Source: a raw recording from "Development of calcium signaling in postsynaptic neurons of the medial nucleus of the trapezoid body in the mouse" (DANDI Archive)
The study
The authors image calcium in MNTB neurons, auditory brainstem relay cells each driven by a giant glutamatergic synapse (calyx of Held), in slices from mice aged one day to three weeks, spanning hearing onset at about day 12. Receptor agonists or electrical stimulus trains are given.

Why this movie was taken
It is one of many recordings made to compare receptor-driven calcium signals across ages. Here a postnatal day 8 slice (sex not determined) receives NMDA, an NMDA receptor agonist, in a run that also tests the blocker AP5. Times, order and doses are not stored. Widefield GCaMP fluorescence brightens as calcium rises. Left: fluorescence at fixed contrast, not corrected for bleaching. Right: dF/F against the first 40 s, smoothed and roughly corrected for bleaching; black is -17.3%, dark grey is no change, white is +51.9%. The clip runs 0 to 29.91 min in 200 frames, about 9 s apart (one raw frame in three, pixels binned 3x3), so brief events may be missed. Motion is not corrected: paired light and dark edges suggest movement, slowly darkening cells may be bleaching, and bands or uniform shifts may be optical. Scale is not recorded; the view may be rotated or mirrored.

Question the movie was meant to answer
Does calcium in MNTB neurons at this age change during a run with NMDA and AP5, and if so when and in which cells?

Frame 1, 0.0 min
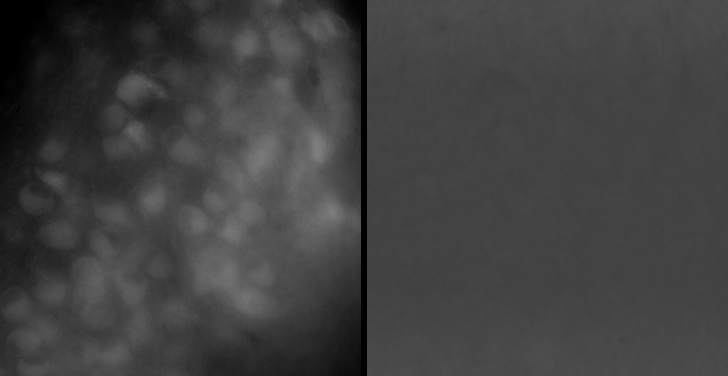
The principal neurons of the MNTB fill this slice as packed, rounded cell bodies, most of them evenly filled with GCaMP and a few brighter on one side; the haze between them is probably neuropil and out-of-focus cells deeper in the tissue. Each neuron normally receives one calyx of Held, whose glutamate opens AMPA and NMDA receptors on the soma, and it relays that input as glycinergic inhibition to other auditory nuclei. At postnatal day 8, before hearing onset, other work finds that these neurons carry mainly GluN2A/2B receptors, replaced by GluN2A/2C later [PMC5541344]; studies differ on whether the NMDA current shrinks with age or is kept and made faster.

Applied NMDA bypasses the calyx and can reach receptors inside and outside the synapse. Calcium would enter through the receptor channels, once depolarization relieves their magnesium block, and probably also through voltage-gated calcium channels. AP5 competes for the receptor's glutamate site, so it should prevent the rise if NMDA receptors start it.

For now the neurons appear to be at rest: no soma stands out in dF/F. That flatness is partly built in, because this frame belongs to the baseline. Resting brightness differs between cells, but it may reflect GCaMP expression or depth as much as calcium, so it cannot predict which neurons will respond.

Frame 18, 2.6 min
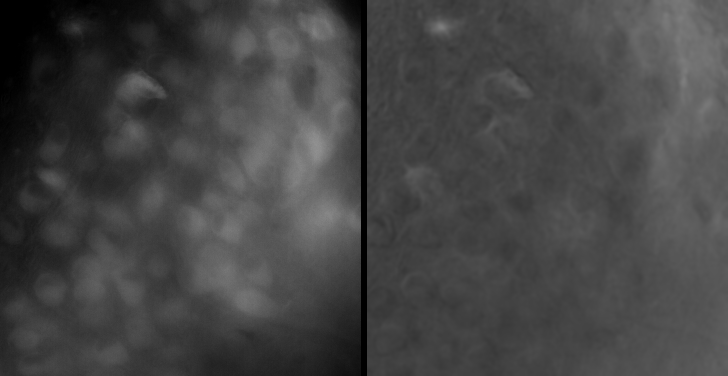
Calcium is beginning to rise, and the dense side of the nucleus leads, so NMDA is probably now reaching the tissue, though its arrival is not marked. Until about 2.25 min the neurons showed only weak paired edges and slow dimming, which fit drift and bleaching. At 2.4 min the outer part of the dense side lifts by 2 to 4 percentage points, and by 2.6 min it has gained 8 to 15 points while most of the sparse side has gained about 2. The dense rise is a diffuse sheet in which few somata stand out, as dendrites and out-of-focus neurons taking up calcium would look.

One small, previously dim cell at the sparsely labelled margin brightens sharply at the same time, by about 12 points, while its surroundings barely change. It had been gaining contrast slowly since before 2 min as the slice drifted, so a focus change may add to its rise. The crescent-shaped cell and another neuron near that margin have risen slightly.

Most in-focus neurons on the sparse side remain near baseline. Uneven onset could reflect drug access, receptor number, or how readily each cell depolarizes enough to relieve the magnesium block; without AP5 its source is unproven.

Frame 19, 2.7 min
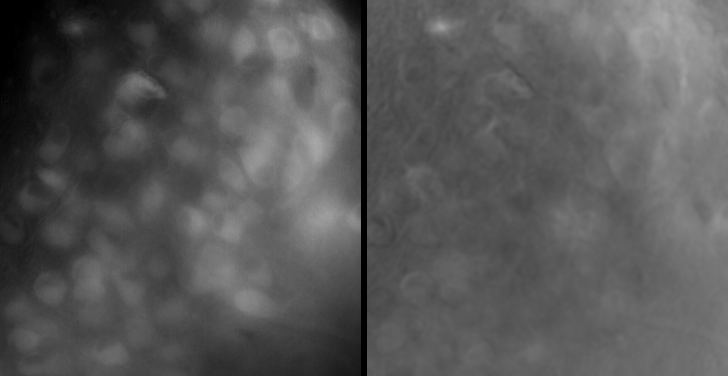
Calcium is now rising across much of the nucleus, and the principal neurons themselves are joining in. Within about 9 s the diffuse increase on the densely labelled side has strengthened and extended toward the middle. Individual somata there, and several at the far end of the sparse side, now stand out as rounded rises in dF/F and look brighter in the fluorescence. That makes a purely optical shift less likely, although a small focus change could sharpen some outlines.

The increase is still modest and graded, about 13% on the dense side and 6% on the sparse side. This would fit NMDA reaching the tissue unevenly, with each neuron's calcium climbing as depolarization relieves magnesium block and probably recruits voltage-gated channels. Neuropil and deeper cells probably supply much of the broad glow.

The small margin cell rises too, to about 22%, but its surroundings gain nearly as much, so most of this step may be shared glow rather than more calcium in that cell.

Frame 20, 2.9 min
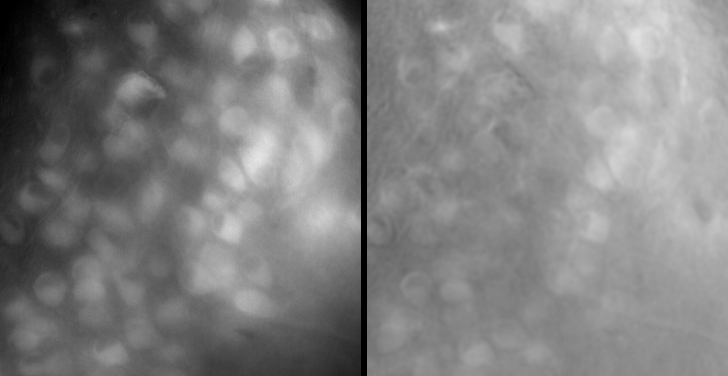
The calcium rise has become a nucleus-wide response, and it is accelerating: this 9 s step is about twice the one before. On the densely labelled side, a chain of principal neurons that had been nearly lost in the diffuse glow now stands out, each soma climbing above its surroundings in dF/F. Neurons at the far end of the sparse side and several near its margin have joined them. Such speeding up would fit positive feedback, in which NMDA current depolarizes the cell, relieves more magnesium block and probably opens voltage-gated calcium channels, but rising NMDA concentration could do the same.

Recruitment is still unequal. The dense side has reached about 31% and the sparse side about 19%, and the crescent-shaped cell and its neighbours hardly separate from the tissue around them, perhaps because drug reaches them later or their receptors or health differ. The tissue between somata has brightened too, probably from dendrites and deeper neurons, with some optical contribution possible. The small margin cell brightens again, now by slightly less than its surroundings, so its early lead is being absorbed into the general response.

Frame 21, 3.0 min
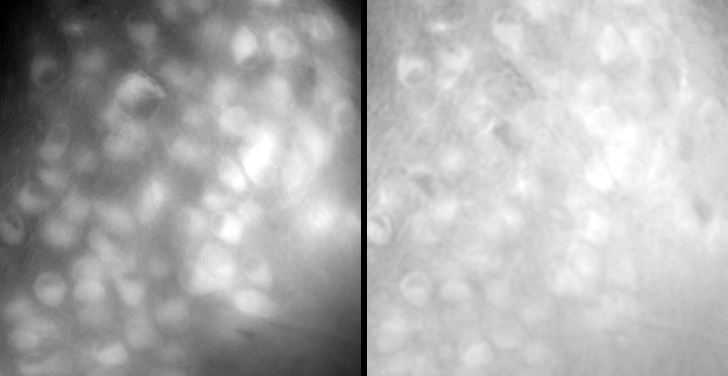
The sparse side is now catching up: it makes its largest jump yet, about 20 percentage points, while the dense side, which jumped most one step ago, begins to slow. Between the labelled cells of the sparse side, dF/F roughly doubles in about 9 s. Neurons in the middle of that side, nearly flat two steps ago, now stand out as somata, and so do dim cells at its margin. The crescent-shaped cell reaches about 37%, close to its neighbours. The half-way point of the rise has swept from the outer dense side to the sparse side in roughly 17 s. That lag looks more like delayed drug access or a later depolarization threshold than a lack of receptors. A few somata in the chain reach the top of the display, so their real peak may be hidden.

Calcium probably enters through NMDA receptors and voltage-gated channels together. Released glutamate could add to it, though in rat calyces of this age NMDA depresses evoked release [PMC5541344]. Brightening of individual somata in raw fluorescence supports a cellular response, but scattered light or a focus change may inflate the broad lift. Without an identifiable AP5 period, NMDA receptor dependence remains untested.

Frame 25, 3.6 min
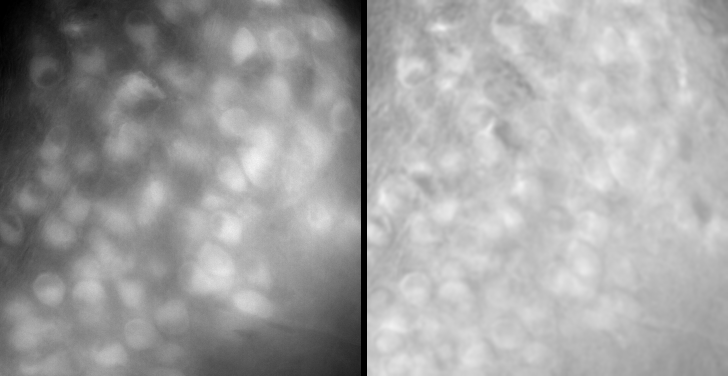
Calcium has passed its peak and is now being cleared faster than it enters. The neurons climbed a little further until about 3.2 min, when more of the dense-side chain reached the top of the display, then declined over the next half minute. Fluorescence falls in the raw signal too, so the bleaching correction did not create the decline.

Recovery is uneven. Part of the dense-side chain has lost about a quarter of its peak rise, while several sparse-side somata have lost nearer a sixth and stand out more clearly as the glow around them fades. A passing pulse of NMDA could produce this order, and thin dendrites probably clear calcium faster than somata. The small margin cell stays bright, losing little.

Pumps, sodium-calcium exchange and mitochondria probably remove the calcium as influx weakens, through NMDA washout, receptor desensitization or channel inactivation. AP5 could also end influx, but nothing here marks its arrival. All of the nucleus still lies well above baseline, including the crescent-shaped cell, which at about 31% is only slightly below its neighbours.

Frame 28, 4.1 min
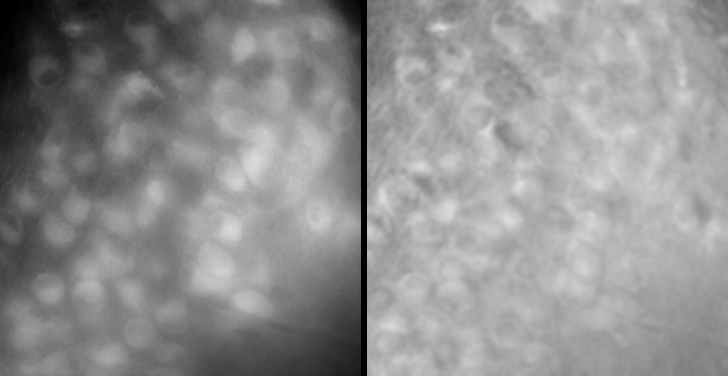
Calcium keeps falling across the nucleus, now in the sparse-side neurons as well as on the dense side, so clearance is outpacing influx almost everywhere. The decline is smooth over about half a minute, with no abrupt drop. That would suit pumps, exchangers and mitochondria working against waning influx as NMDA washes out or its receptors desensitize; gradual AP5 arrival could look the same.

Recovery remains incomplete and differs between cells. Several sparse-side somata sink toward the surrounding glow, some leaving only a rim, while a few in the middle of that side stay distinctly bright, perhaps because they loaded more calcium or still admit some. Rims could reflect calcium or GCaMP distribution within the soma, but motion or focus can produce them too. The small margin cell stays brighter than its surroundings.

The crescent-shaped cell is down to about 24%, a little lower than the tissue around it at about 29%. It may be clearing faster, but the slice is drifting and an originally bright cell moving off its starting place would read low in dF/F.

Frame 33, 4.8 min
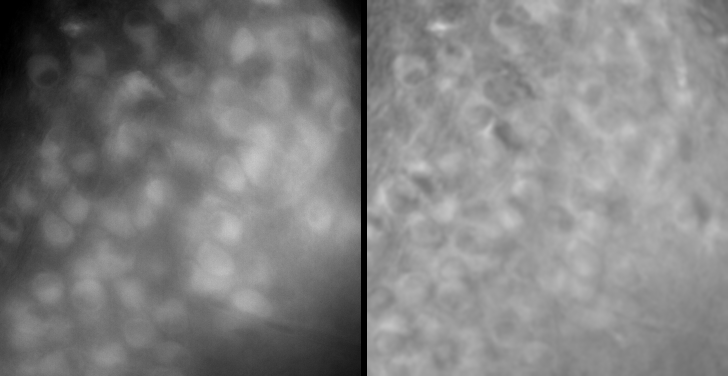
Calcium keeps draining from the neurons, and the nucleus is still well above baseline more than a minute and a half after the peak. After a near pause around 4.2 min, somata and the tissue between them dim together in small steps, in raw fluorescence as well as dF/F. GCaMP typically releases calcium within seconds, so so long a tail probably means lingering influx from NMDA still in the slice, or mitochondria slowly returning calcium they took up. A lasting focus shift could add to the broad offset.

The dense-side chain has lost most of its contrast, while a few neurons in the middle of the sparse side remain distinct. Several neighbours now look darker than their surroundings, some with brighter rims, so their somata may have recovered further than nearby dendrites and deeper cells, though drift can also create such outlines. The small margin cell stays bright. No abrupt drop suggests AP5 arriving, but its gradual action remains possible.

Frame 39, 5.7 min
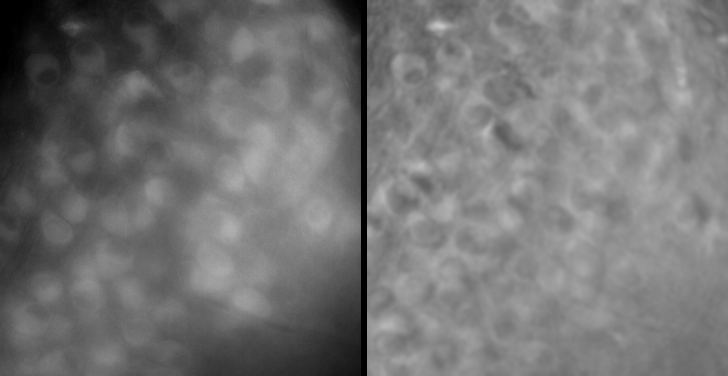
Calcium is still draining from the whole nucleus, slowly and almost in unison, so influx has probably not yet stopped but is waning. Over this minute, somata and the tissue between them lose a similar share of signal in gentle steps, and raw fluorescence falls too. NMDA washing out slowly, or mitochondria releasing stored calcium, would produce such a shared tail; bleaching and scattered light from deeper cells may also help make it look uniform.

The differences between neurons barely change. A few mid-sparse-side somata remain brightest, though they fade along with the rest, and their darker neighbours keep bright rims. Those darker cells still read above baseline. A pattern this fixed suggests that a lasting displacement or focus change shapes part of it, so I would lean less on differing recovery than I did at 4.8 min. The small margin cell remains bright. No neuron reactivates, and no sudden drop marks AP5.

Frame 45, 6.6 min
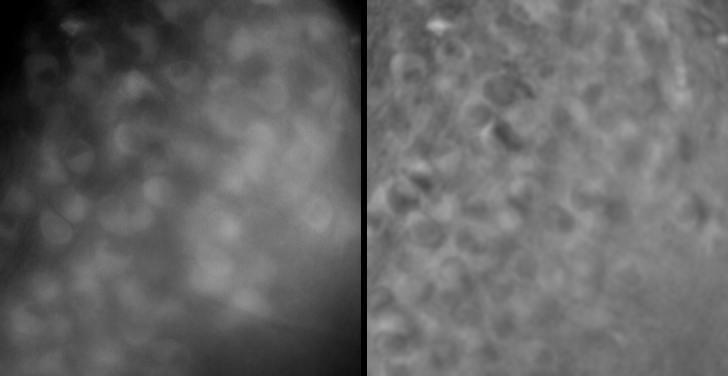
Calcium is still slowly leaving the neurons, and the nucleus is closer to rest but not there, more than three minutes after the peak. Somata and the tissue between them fall together in raw fluorescence and dF/F, and the dense-side chain now barely stands out. Most of the nucleus remains modestly above baseline, while the darkest patches, including one beside the crescent-shaped cell, have come close to it.

The slow tail still fits a dwindling NMDA influx balanced against pumps and exchangers, or mitochondria returning calcium; bleaching could contribute. The last 9 s step looks slightly larger, but it is too small and too shared to be read as AP5 arriving.

Several sparse-side neurons show crisper outlines in raw fluorescence, one with a darker wedge inside. Fading out-of-focus glow would unmask such edges, and a small focus shift probably adds to them. The bright margin cell persists, and no neuron reactivates.

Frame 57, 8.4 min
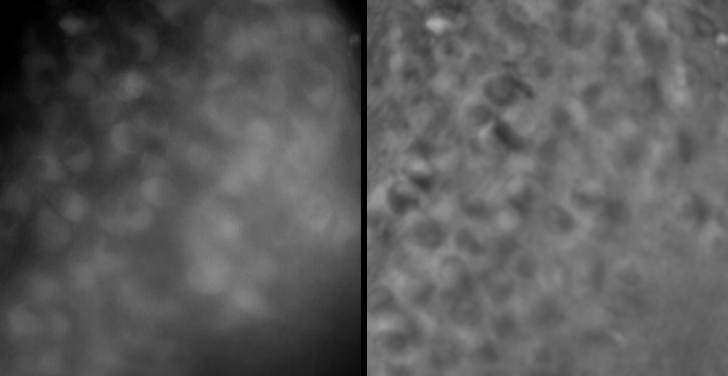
Calcium is still draining from the neurons, and five minutes after the peak most of the nucleus lies only modestly above baseline. Somata and the tissue between them have again dimmed together, in raw fluorescence and dF/F. One sharper step near 7.6 min falls as bands across the whole view regardless of cells, so it is an illumination change; after it the fall continues at a gentler pace, with nothing that would mark AP5. Such slowing is what waning NMDA influx and finishing clearance would give.

A few sparse-side neurons depart from this shared decline. One ring-like soma near the margin loses much of its brightness, and the sharp-edged neurons I described at 6.6 min blur again. Their calcium may have fallen further, but neighbouring outlines also shift slightly, so renewed drift probably explains part of it.

The darkest patches, beside the crescent-shaped cell and near the margin, now read about baseline or slightly below. Displacement or bleaching is a likelier cause than calcium falling under its resting level. The bright margin cell persists, and no neuron reactivates.

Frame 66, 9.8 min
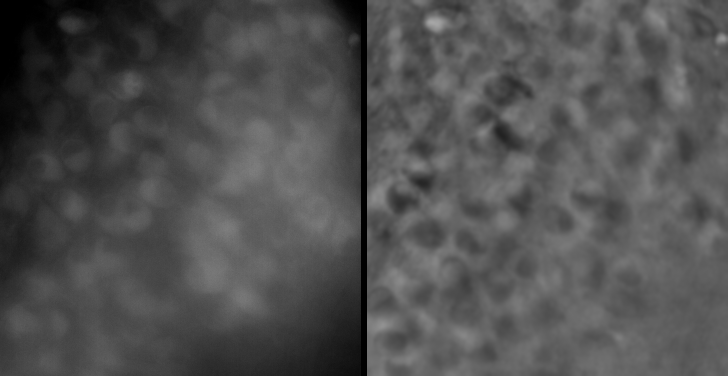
Calcium is still easing down across the nucleus, more slowly than just after the peak, and no neuron reactivates. Somata and the tissue between them dim together in small steps, in raw fluorescence and dF/F, leaving most of the nucleus about 8% above baseline more than six minutes after the peak. Even without any bleaching correction the fluorescence is still some 5% above its level in the first minute, so the correction alone does not make this remainder. Influx and clearance are probably close to balance, with residual NMDA or mitochondrial calcium release sustaining it, though a lasting focus change could account for part.

The mosaic between cells is almost frozen in dF/F: darker somata keep their brighter surroundings, and the few brighter mid-sparse-side neurons fade along with everything else. Neurons clearing calcium at their own rates should change rank over time, so this supports displacement as a large part of the pattern. Patches beside the crescent-shaped cell sit at or below baseline, probably for that reason. The bright margin cell persists. A decline this gradual gives no sign of when AP5 arrives.

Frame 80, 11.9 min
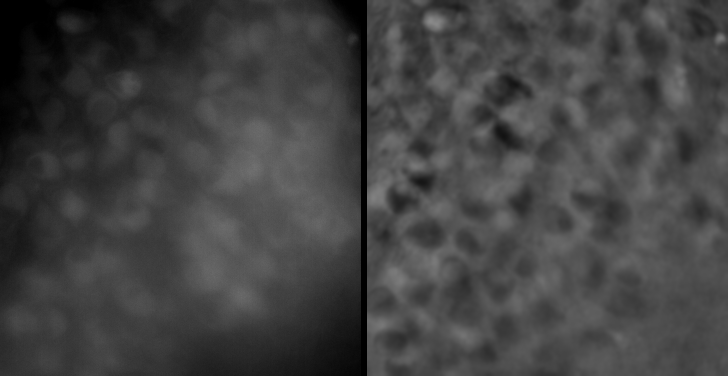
The neurons keep drifting toward rest without a new calcium event, and more than eight minutes after the peak the nucleus is only slightly above baseline. Somata and the tissue between them dim together in raw fluorescence and dF/F, perhaps a little faster near the end. A shared decline this small could be the last NMDA-driven influx fading while pumps and exchangers finish clearance, but bleaching beyond what the rough correction removes would look the same.

More sparse-side somata now read about baseline or below, while the spaces around them stay brighter. Calcium is unlikely to have fallen far below rest in just those cells. One round soma there gains a clearer rim while a neighbour's half-bright interior fades, which points to a slow focus shift as well.

The bright margin cell persists. With so little elevation left to block, AP5 arriving now would barely show; a fresh NMDA application that fails to raise calcium would be more informative, but none is marked.

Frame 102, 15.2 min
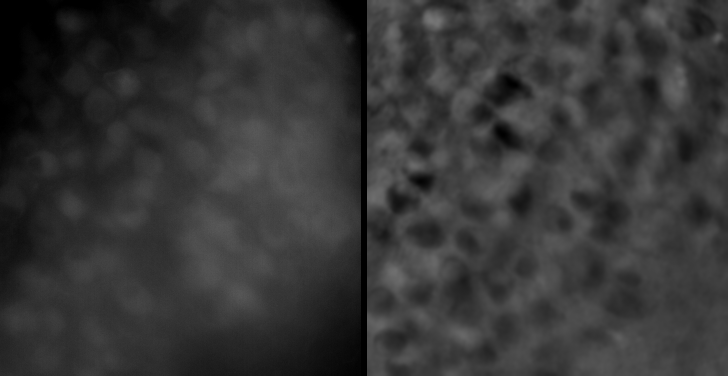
The nucleus has settled close to its baseline calcium level, with no new response in the neurons nearly twelve minutes after the peak. Somata and the tissue between them dim together by a small amount in both raw fluorescence and dF/F. The last NMDA-driven influx may be ending, but with so little elevation left, bleaching that the rough correction misses is at least as likely. More somata now read below baseline, and they are the same ones as before, simply darker, which suits bleaching on top of displacement better than calcium falling under rest.

The bright margin cell goes on fading, losing more than its surroundings in both signals, as it has gradually since well before this interval. It may be clearing calcium slowly, though its outline also softens and shifts, so the continuing drift could explain it. No second NMDA rise appears, but without a marked application this cannot be credited to AP5.

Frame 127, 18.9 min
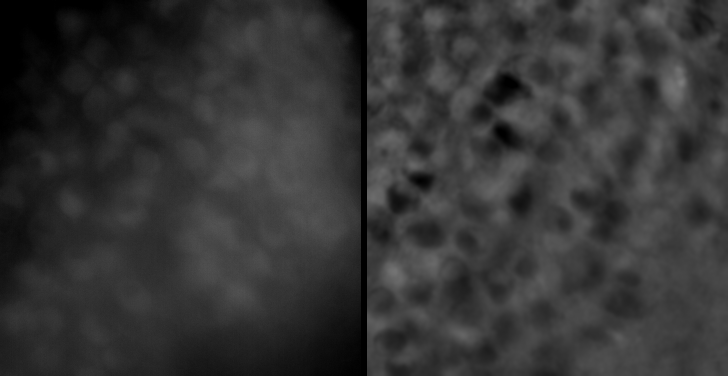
Calcium in the neurons stays close to baseline for most of this interval, then starts to rise again at its very end. Through about 18.3 min the somata and the tissue between them only dim slowly, so influx and clearance are roughly balanced, apart from bleaching.

From about 18.6 min the dense side lifts for three steps in a row, its outer part by 3 to 4 percentage points, in raw fluorescence as well as dF/F, while the sparse side gains about 1. An illumination change should lift both sides alike, so early calcium entry is more likely, and this side also led the first response. It remains too small to rule out a focus change.

An elongated patch on the dense side is the brightest spot in dF/F, but it need not be a responding neuron. It covers what was a dark gap between labelled cells at the start, now filled by drifted, blurred tissue, so it starts from a low baseline and exaggerates whatever its surroundings do. The small margin cell fades further, and the darkest patches keep their places, as expected of a slow, continuing drift. Nothing here identifies AP5.

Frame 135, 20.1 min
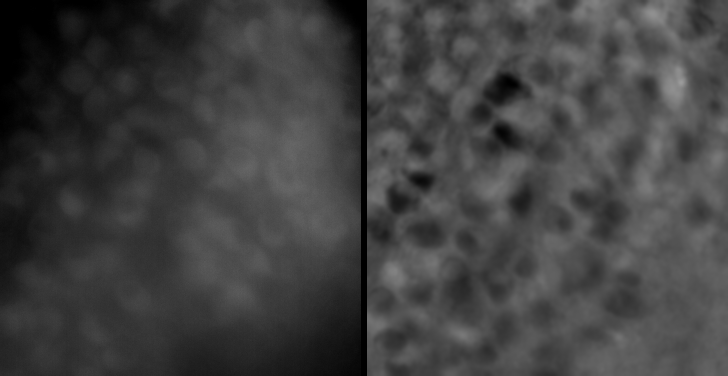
Calcium is probably rising again, mainly on the densely labelled side, so the slight lift at 18.9 min now looks like the start of a second response. The climb continues without a pause, is steepest around 19 min and flattens from about 19.7 min. The dense side has gained some 8 percentage points since before the rise and the sparse side about 4, in raw fluorescence as well as dF/F. The gain is largest at the outer dense side, the same gradient as the opening of the first response, which renewed NMDA entry from the same direction would explain. Uniform lamp flicker would not give that gradient.

This rise is slower than the first and far smaller, about a fifth of it on the dense side and a tenth on the sparse side. Few somata separate from the glow: darker somata are lifted without losing their contrast. Dendrites and deeper neurons may therefore supply much of the signal, though the in-focus layer is now blurred and single cells would be harder to see. A focus change could still contribute.

AP5 could be restraining an NMDA response, but so could a lower dose, desensitized receptors or drug still arriving. The coming minutes should help distinguish a weak response from an early one.

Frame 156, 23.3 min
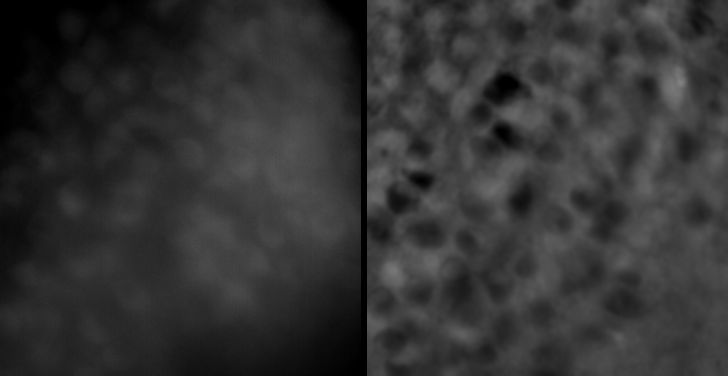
The second calcium rise stayed weak and is now draining away, so the response at 20.1 min was near its maximum, reached about 20.4 min, rather than an early stage of a larger one. From about 20.6 min the somata and the tissue between them dim smoothly together, most on the dense side that had gained most, in raw fluorescence as well as dF/F. By 23.3 min the dense side is only slightly above its level before the rise. The elongated patch fades with its surroundings, which fits a filled gap following the tissue around it.

Calcium never accelerated as it did the first time, and no wave of somata stood out from the glow. If NMDA was reapplied, depolarization was probably too weak to relieve much magnesium block or recruit voltage-gated channels, leaving pumps and exchangers to clear a small load. AP5 would produce that, but so would a lower dose or desensitized receptors. A focus change could contribute, but it would have to reproduce the same dense-to-sparse gradient twice. The darkest somata keep their places, still suggesting displacement. A later strong response would argue against lasting loss of responsiveness.

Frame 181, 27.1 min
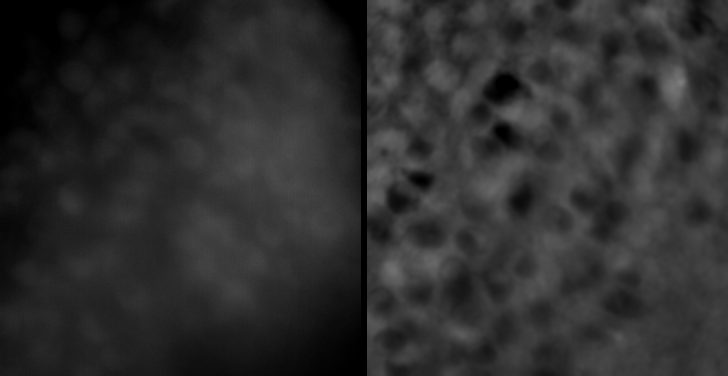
The neurons have returned to a steady state, with calcium entry and removal roughly balanced and no new response in nearly four minutes. Somata and the tissue between them dim only slightly, in raw fluorescence and dF/F, and much of that small loss could be bleaching or the last of the weak second rise being cleared.

The elongated patch on the dense side stays brighter than its neighbours in dF/F and barely fades. It need not be holding calcium: it lies over what was an unlabelled gap at the start, and in raw fluorescence it is hardly brighter than the tissue around it. The darker somata keep their places and contrast for the matching reason, since bright neurons once lay there.

This quiet cannot show AP5 block: without a marked NMDA challenge, blocked receptors and unstimulated receptors look the same. Nor has a strong later response yet shown that the neurons can still respond fully.

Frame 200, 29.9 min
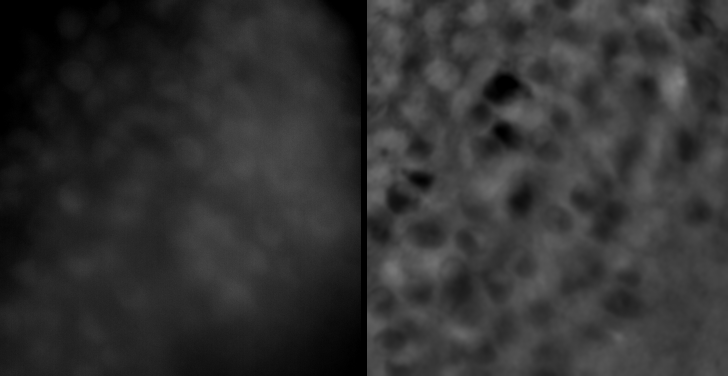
The neurons end the recording at a steady calcium level, with no third response. Somata and the tissue between them barely change; dF/F is lighter by 1 to 2 percentage points at the end, but raw fluorescence changes by less than 1%, so this is probably the bleaching correction rather than calcium entry. That correction is anchored to these last seconds, so the return to exactly baseline is partly built in. The elongated patch and the darker somata keep their outlines, again favouring lasting displacement over cells still handling calcium.

Over the whole run, the neurons gave one strong response, beginning between 2.4 and 2.6 min, peaking around 3.2 min and involving most of the nucleus, and one weak, diffuse rise that began near 18.6 min and peaked near 20.4 min. The first shows that these prehearing neurons can mount a large calcium rise, probably to NMDA. The second shares the first one's dense-to-sparse gradient and could be a challenge restrained by AP5, but a lower dose, desensitization or some focus change remains possible. No strong response followed it, so neither block nor recovery from block is demonstrated here; drug times would be needed.

